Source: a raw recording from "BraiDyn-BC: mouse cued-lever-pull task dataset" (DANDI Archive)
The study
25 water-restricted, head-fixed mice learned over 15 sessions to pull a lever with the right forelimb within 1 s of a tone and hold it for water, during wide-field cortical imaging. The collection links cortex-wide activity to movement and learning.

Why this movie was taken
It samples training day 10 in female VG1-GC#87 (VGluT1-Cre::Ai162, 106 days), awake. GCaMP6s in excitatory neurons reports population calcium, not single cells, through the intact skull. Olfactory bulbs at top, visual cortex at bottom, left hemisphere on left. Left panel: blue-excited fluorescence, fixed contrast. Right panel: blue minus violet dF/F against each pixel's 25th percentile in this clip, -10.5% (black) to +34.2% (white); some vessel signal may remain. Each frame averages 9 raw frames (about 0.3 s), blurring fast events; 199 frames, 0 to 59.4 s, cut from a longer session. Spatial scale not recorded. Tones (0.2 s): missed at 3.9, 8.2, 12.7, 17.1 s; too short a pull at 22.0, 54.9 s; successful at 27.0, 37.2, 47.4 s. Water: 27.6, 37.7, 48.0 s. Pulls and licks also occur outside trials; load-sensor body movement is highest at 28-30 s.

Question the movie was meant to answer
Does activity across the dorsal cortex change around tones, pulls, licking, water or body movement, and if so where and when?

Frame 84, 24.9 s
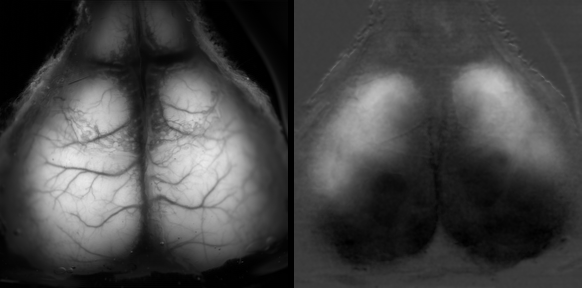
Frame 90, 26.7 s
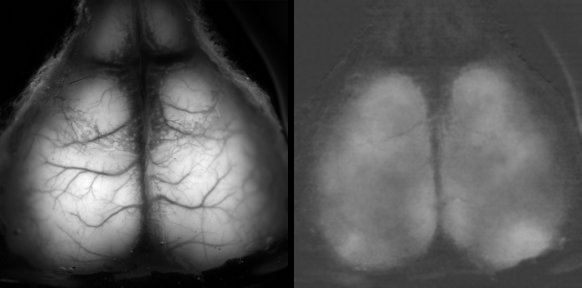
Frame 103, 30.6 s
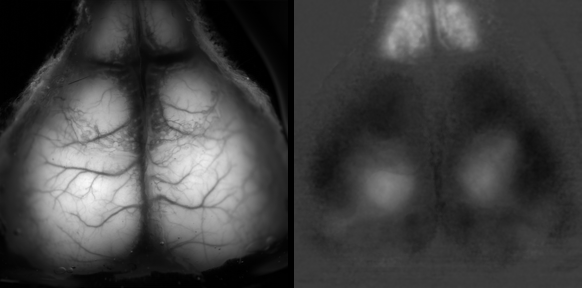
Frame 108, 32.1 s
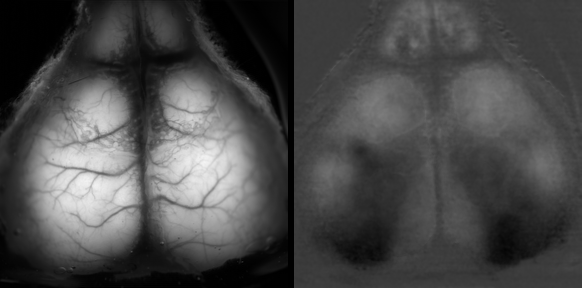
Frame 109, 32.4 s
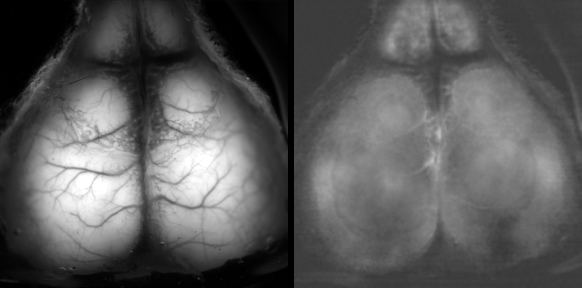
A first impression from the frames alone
Later tones come at a nearly constant delay after the last lever movement, so pre-tone activity could be timed anticipation. Using the event times in the background and notes, the last lever contact or pull ends at about 23.6, 33.8, 43.9 and 51.1 s, and the next tones come at 27.0, 37.2, 47.4 and 54.9 s. The delays are about 3.4-3.8 s. If the task resets its wait period after a pull, the mouse can predict the tone from its own last movement. The frontal rises at 46.8 and 54.0 s, both before the tone, could then be interval timing rather than spontaneous recovery. The same regularity means that post-movement rebound, anticipation and tone response cannot be separated by aligning to the tone alone. The notes treat pre-tone recovery as unrelated to the cue.

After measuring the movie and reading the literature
Tone timing follows task rule; no anticipation shown
In 12 of 12 cases in four mice the tone came 3.3 to 4 seconds after the mouse last let go of the lever, as the task was programmed to do, while frontal cortex rose clearly before only 4 of those 12 tones and made similar rises when the same mouse rested with no tones, even before training.

First, what could not be done: the decisive test, aligning a whole session to lever release with face and paw movement removed, cannot be run on a 60 s clip. The cause of the cortical rises is therefore untested.

The first reader noticed that later tones arrive at a steady delay after the mouse last let go of the lever. That is real and designed. In 12 of 12 cases, in four mice, a tone following a recent release came 3.3-4.0 s after it. The Methods say the interval is drawn from 3-4 s and that a pull within it adds another 3-4 s. A mouse could in principle predict the tone to within a second, and in these trials aligning to the tone nearly aligns to release. The other 5 of 17 tones are not tied to a release this way.

The neural claim is not established. In the main clip frontal cortex rises before 3 of 5 release-reset tones (3.9, 47.4 and 54.9 s). Before 27.0 s it peaks before any tone was permitted and is falling; before 37.2 s it sits near its minimum. Random times do as well (p=0.16 for five tones, p=0.22 for the reader's four), and across four mice 4 of 12 such tones show a rise (pooled p=0.30). The largest pre-tone rise precedes a missed tone at 8.2 s, long after any release.

The plainer reading is ongoing activity. The maps seen before 47.4 and 54.9 s recur in both tone-free rest recordings of this mouse, 4-5 times in the one after training and 9-13 times in the one before training, so such rises need neither tones nor learning of this task. I did not test how specific the matching is.

Evidence against that reading should be plain. Three of eight releases are followed by a frontal upstroke at 2.75-2.85 s, close to the 3 s minimum wait (p=0.049, window chosen afterwards; one coincides with an uncued pull). With five tones only a large effect could be seen. I first gave weight to preparation of the next pull; a matching test found a rise before only 2 of 42 uncued pulls, so I lowered it, noting that decay from earlier pulls biases that measure downward.

Averaging, baseline choice and violet subtraction do not explain the rises, which appear in blue-only data.

The rule is in the source paper. Anticipatory motor-cortex rises before trial onset are known from Orsolic et al. (PMC8186564), and mice can learn a 3 s lever lockout (PMC9671502). Anticipation timed from the animal's own release would be a new case; this clip neither shows nor excludes it. One 5.0 s gap without a tone after a reward stays unexplained; a reward phase may lengthen it.

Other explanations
Timed anticipation of the tone (about 12%). For: the tone is predictable to within 1 s; 3 of 5 reset tones in the main clip have a rise; the lag cluster above (p=0.049, post hoc). Against: absent before 37.2 s, spent before 27.0 s, 1 of 7 in three other mice, same map before any training; 71 of 291 trials rewarded.

Preparation of the next self-paced pull (about 8%; lowered after). For: an upstroke falls just before or with the uncued pulls at 32.8, 43.0 and 58.7 s; 38 of 42 uncued re-pulls in other mice come 1.5-3.5 s after release. Against: the same 0.9 s window shows a rise above 2% before only 2 of 42 tested uncued pulls in four mice (1 of 4 in the main clip), although decay of the previous pull's signal pulls this measure down, as it does for tones.

Small unmeasured movement or arousal (not separable from ongoing activity): the load sensor is given only as 2 s means; 24-26 s (0.4) and 46-48 s (0.5) are quiet, 54-56 s is not (1.6). Face and paw video not available.

Fixed-lag rebound (about 5%): lags span 0.85-4.15 s, though three cluster at 2.75-2.85 s.

Processing artefact (about 3%): see tried_and_rejected.

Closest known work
Nearest for the timing: PMC12307678 (opened by passages), which states the rule; nothing is left as new there. Nearest for the cortical claim: PMC8186564, Orsolic 2021 (opened by passages), an anticipatory wide-field MOp/MOs increase before trial onset in trained animals only, with movement measured, in a visual change task. Left as new would be anticipation timed from the mouse's own last release; this clip does not show it. PMC9671502, Mitelut 2022 (opened by passages): self-initiated pulls with a 3 s lockout, four of six mice learned it, widefield changes seconds before pulls; no tone. PMC13496207, Huang 2026 (opened by passages): ramps in visual/parietal cortex reflect relaxation and elapsed time, not prediction; passive, two-photon. PMC13738511 and PMC13746218 (opened, abstract only): phase of a resting rotational mode at a randomly timed cue predicts lever pulling; whether it uses this dataset was not stated in what I could read.

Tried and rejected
Not runnable: the session-wide release-aligned test of short against long waits, and removal of face and paw movement; only 60 s and 2 s load-sensor means are available. Run: pre-tone rise against random times (4 tones p=0.22; 5 release-reset p=0.16; 3.9-22.0 s tones p=0.35; all nine p=0.23; 12 pooled p=0.30), three window choices, lag clustering (p=0.049, post hoc), pre-pull rise (2 of 42), rise maps in both rest clips. The detector finds clear cases: tone or pull responses at 37.3 and 43.0 s; 13 upstrokes of 6% in 0.6 s in this clip, 9 and 16 in rest.

Could processing have produced it? Not the tone delays, which come from event times. The frontal rises are in the blue-only panel too (r=0.75), so violet subtraction did not create them; blue-only still contains blood-flow signal. The 25th-percentile baseline sets level, not timing. Nine-frame averaging blurs by 0.3 s: the frame ending at 47.4 s could touch the tone given 0.1 s event rounding, but the step at 46.8-47.1 s precedes it. A 60 s excerpt limits numbers and could flatter either reading. Intact-skull light mixes neighbouring areas. ROIs were placed by eye; 0.26% of dF/F pixels clip at black.

